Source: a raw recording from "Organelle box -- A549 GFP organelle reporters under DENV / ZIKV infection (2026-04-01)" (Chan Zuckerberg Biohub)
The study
Live A549 human lung adenocarcinoma cells, each well carrying one GFP-tagged organelle marker (SEC61B, TOMM20, EEA1 or CLTA), were imaged in 3D every 6 h on a spinning-disk confocal in uninfected, dengue-infected and Zika-infected wells, two wells per condition for each marker.

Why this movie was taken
It is one field of many in a systematic collection pairing organelle reporters with label-free phase; it was not chosen for what it shows. This field is from well D3, given dengue virus. Left: GFP-tagged CLTA, a marker for clathrin-coated vesicles, as a maximum projection that may not span the cells' whole depth (gamma 0.7; the brightest parts can saturate). Right: one plane of phase reconstructed from brightfield. Only 4 frames, at 0, 6, 12 and 18 h after the first; filming began a few hours after virus was added, with exact delay and dose not given. Scale 0.352 µm per pixel. No channel reports which cells are infected, and predicted nucleus and membrane channels are not shown. Cells can move, divide or detach unseen between frames. Bleaching, drift and focus are uncorrected. Other fields, including uninfected and Zika wells, share the layout and fixed contrast; fields of one well may overlap and are not independent replicates.

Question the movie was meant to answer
Do the CLTA-GFP signal and its distribution, or the cells' shape and number, change over 18 h in a dengue-virus well, and does any change differ from that in uninfected and Zika wells?

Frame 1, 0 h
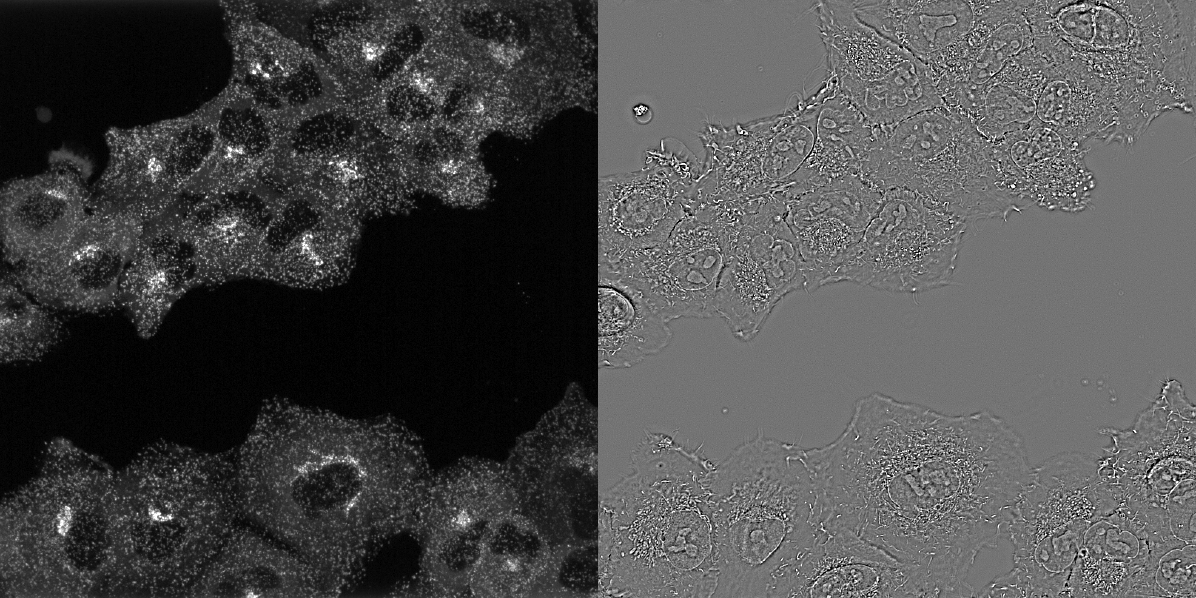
These A549 lung epithelial cells run clathrin traffic at two main sites, and CLTA-GFP, a clathrin light chain, marks both. Clathrin triskelia assemble into coats that bud cargo from the plasma membrane, and from the trans-Golgi network and endosomes, then disassemble back into a cytosolic pool. Here each cell carries hundreds of fine puncta, probably surface pits, vesicles and endosomal coats that the projection overlays, plus a bright cluster beside the nucleus where trans-Golgi and nearby endosomal coats would lie. In one large, widely spread cell in the lower group, that compartment instead curves around much of the nucleus. The haze between puncta fits unassembled clathrin, and the nuclei largely exclude it.

In other work, dengue virus commonly enters by clathrin-mediated endocytosis, then replicates on ER membranes and exits through the Golgi, so infection could disturb either site. Filming began hours after virus was added, so this is an early reference rather than a pre-infection state, and no signal identifies infected cells.

For now the cells look healthy: two flat, adherent islands face a cell-free gap, with intact nuclei, clear nucleoli and thin spread margins. Signal strength and cluster shape already vary between neighbours, so later differences must be judged against that spread.

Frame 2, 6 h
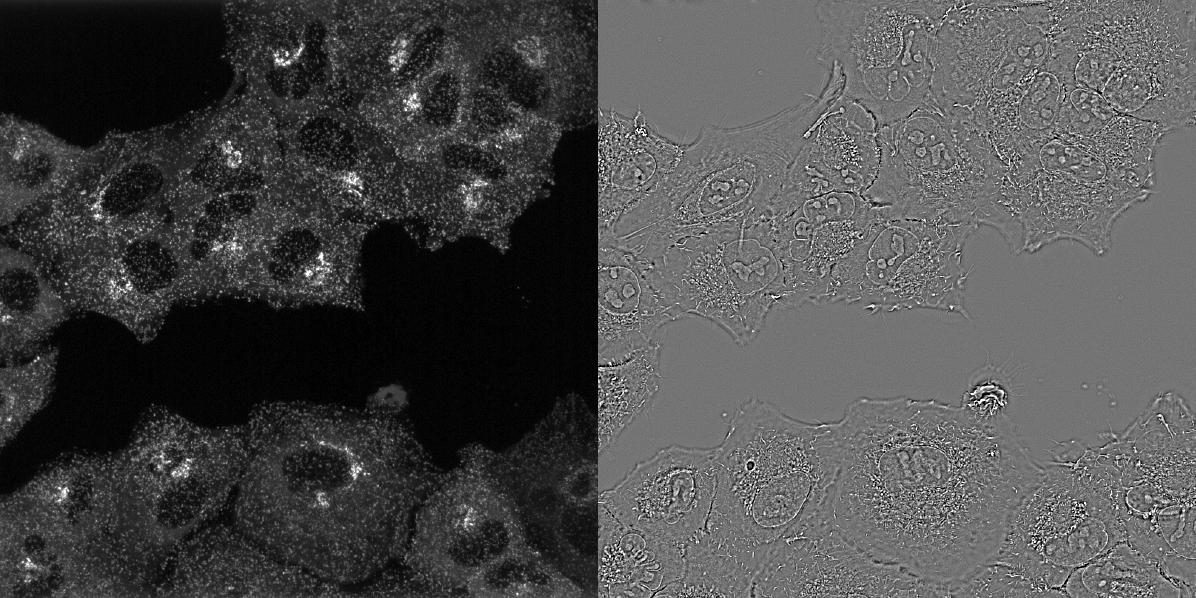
Over these 6 h the epithelial cells keep spreading and migrating as connected sheets. The upper island pushes into open space on its right flank, and cells at its lower left advance, so the main gap loses about a fifth of its area. In the lower island the large cell and its neighbours also close a cell-free hole behind it. Concave free edges between pointed anchorages suggest actomyosin tension, and a thin tail at the upper notch looks like a trailing process.

Clathrin organisation holds through this movement: cells still carry dense puncta at nearly unchanged density and a bright juxtanuclear cluster, so there is no obvious loss of coats or collapse into the cytosol. In the large cell, the curved compartment now lies mostly along one side of the nucleus, with a separate patch below. A lower-island neighbour shows a ring-like cluster facing the gap. Golgi and endosomal repositioning during migration could explain both, so neither is evidence of infection.

The large cell's margin now bears a small rounded body with hazy CLTA, no clear puncta, and folded ridges and fine filaments in phase. It is probably a raised membrane ruffle or retracting fold, although an attached fragment is not excluded. A folded structure like it edged a left-hand cell of the upper island at 0 h and is gone now while cells there remain spread. Spread living cells in an uninfected well carry such bodies too, so they do not point to virus-induced death.

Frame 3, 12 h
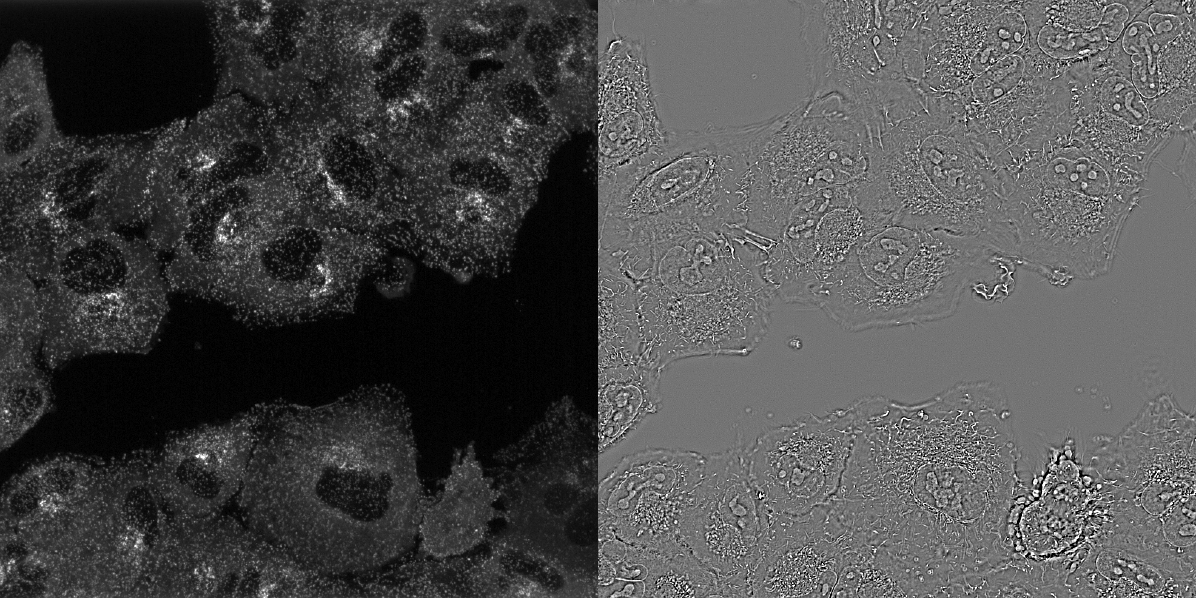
The epithelial cells are still migrating into the gap, now on broader fronts, although it shrinks by only about a tenth over this interval. In the upper island, one cell replaces its pointed anchorage with a wide margin, and its clathrin-rich cluster, earlier beside the nucleus, now lies on the gap-facing side. This fits front-directed Golgi and endosome positioning, though one cell cannot establish it. Narrow openings and probable retraction fibres behind it suggest that local contacts are yielding to traction.

The large lower cell also extends toward the gap, and the folded body at that corner has gone. Its nucleus, now indented, lies farther back. Its curved CLTA compartment has become a broad, punctate patch between nucleus and advancing edge, where granular organelles also gather, and its peak falls from about seven times the cell's typical signal to three. Golgi or endosomal loosening and forward repositioning could explain this; nearby puncta stay resolved, so defocus alone is less likely.

Beside it, a contracted, spiky cell occupies roughly the place of a spread neighbour. It has a partly rounded, blebbed outline, hazy CLTA, and neither a nuclear outline nor a juxtanuclear cluster. Mitosis could explain all of these, because cells then round up, dissolve the nuclear envelope and disperse the Golgi (PMC6664238); its irregular shape keeps retraction or death possible. Most cells keep puncta and clusters, so the field shows no uniform clathrin response attributable to dengue.

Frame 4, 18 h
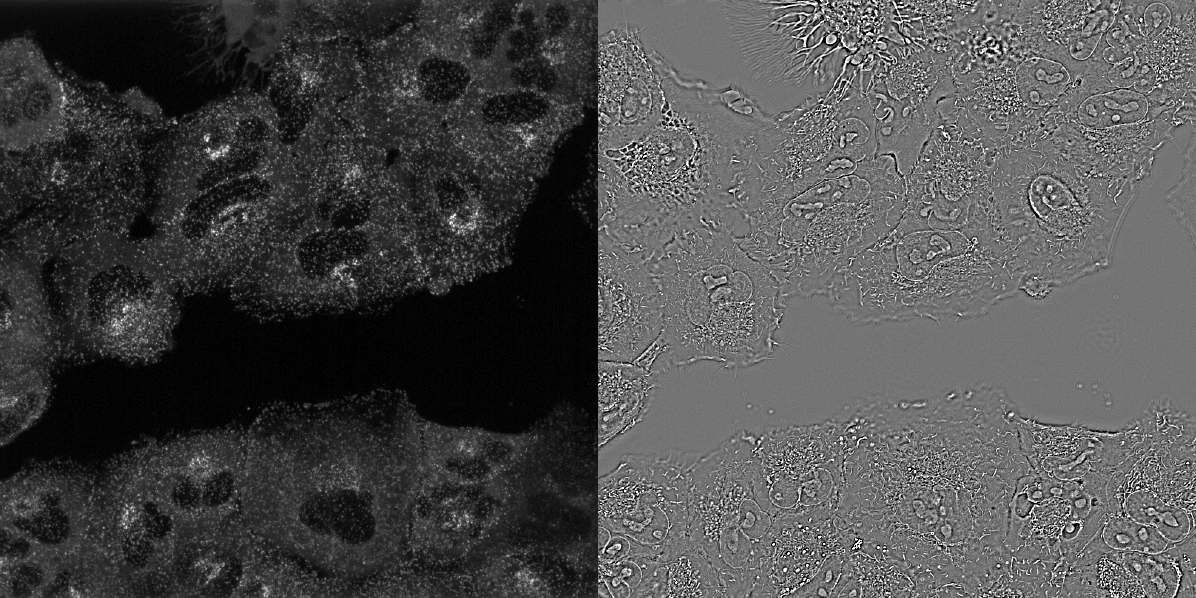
The epithelial sheets continue to rearrange, and the biggest changes are still confined to single cells. Where the spiky, contracted cell stood in the lower island, flat cytoplasm now holds two CLTA clusters. One sits by a pair of nuclear profiles, the other is ringed by several small rounded ones, as in a micronucleated cell. Rounding without a nucleus, then two clusters with reformed nuclei, best fits division, perhaps with faulty chromosome segregation, although respreading or neighbours filling a vacancy cannot be excluded.

In the upper notch, a strongly contracted cell now radiates branching, probably retraction, fibres. Its CLTA is smooth haze with few puncta, interrupted by rounded dark areas that could be nuclear lobes or vacuoles. If they are nuclear, death or retraction is likelier than mitosis. Cells at the left spread into that notch, while the main gap narrows by only about 5%.

Most cells keep puncta and a juxtanuclear cluster, but several lower-island clusters look looser, and the field's brightest CLTA signal is now about a third below its 0 h level. Uninfected wells dim by about a fifth, so bleaching or another shared change probably contributes. The large cell's compartment remains diffuse, so its change has lasted at least 6 h. In the lower-left cell of the upper island, puncta concentrate toward the gap beneath a more rounded margin. Over 18 h no wholesale coat loss emerges, and without an infection label none of these single-cell changes can be assigned to dengue.

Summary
Clathrin coats bud cargo from the plasma membrane, trans-Golgi network and endosomes, then disassemble into a cytosolic pool. CLTA-GFP follows this cycle as scattered puncta, a juxtanuclear cluster and diffuse haze. Images 6 h apart show where coats lie, not how fast they turn over. At 0 h, A549 cells in two spread islands carried many puncta and mostly compact clusters. By 6 h the islands were advancing along concave, probably tension-bearing edges, and by 12 h some fronts had broadened. The main gap shrank by about a fifth, a tenth and a twentieth in successive intervals and was still open at 18 h. Puncta persisted in most cells throughout. The large lower cell's curved compartment shifted to one side of its nucleus at 6 h, then was a loose, gap-facing patch at 12 and 18 h. Its neighbour's place held a contracted cell without a visible nucleus at 12 h, but two CLTA clusters and several nuclear profiles at 18 h, which best fits division. A different contracted cell with branching fibres appeared at the upper notch at 18 h. By then several lower-island clusters also looked dimmer or looser than at 0 h.

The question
This movie answers the question partly. Cell shape and arrangement clearly change: cell cover rises from about 61% to 76% of the field, and single cells are strongly contracted at 12 and 18 h. Peripheral CLTA puncta persist, while the brightest signal, mostly juxtanuclear, falls by about a third. More nuclear profiles appear in the lower island by 18 h, but division cannot be separated from migration, and no reliable trend in cell number emerges.

Six fields were compared: two uninfected, one Zika and three dengue including this one. Spreading occurs in all of them. Bright CLTA signal also falls in all, by about 18–22% in uninfected wells, 26% in Zika and 25–40% in dengue, so much of the change is shared and bleaching may contribute. Typical haze within cells fell about 8–17% in the dengue and Zika fields but rose about 9% in the uninfected ones. That is a lead, not a demonstrated difference: there are too few fields, neighbours vary widely, and no label shows which cells are infected.

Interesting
1. The large cell loses its compact CLTA compartment between 6 and 12 h, its peak falling from about seven to three times the cell's typical signal, while its nucleus becomes indented, then lobed by 18 h. Golgi or endosomal dispersal, perhaps with cytoskeletal or nuclear remodelling, could link these. Dengue and Zika infection expand the Golgi in other cell lines (PMC8648732), and a similarly large cell in an uninfected well keeps its curved compartment, but single cells cannot decide. I am fairly confident of the change, but not of its cause. Co-imaging TGN46, EEA1, microtubules and dengue NS3 in full-depth stacks would test this.

2. The contracted cell at 12 h is replaced by spread cytoplasm with two CLTA clusters at 18 h, one ringed by small nuclear profiles. Division, possibly with faulty segregation, fits best at moderate confidence; respreading or neighbour invasion remains possible. A nuclear and membrane reporter, imaged every 5–10 min with a caspase dye, would separate them.

3. At 18 h, a left-hand cell of the upper island has coarse, dark-edged perinuclear structures in phase, with sparse CLTA clustering. Vacuolation, lipid droplets or altered focus are possible; confidence is low. Lipid-droplet, LysoTracker and viral-antigen staining, scored blind across conditions, would distinguish them.

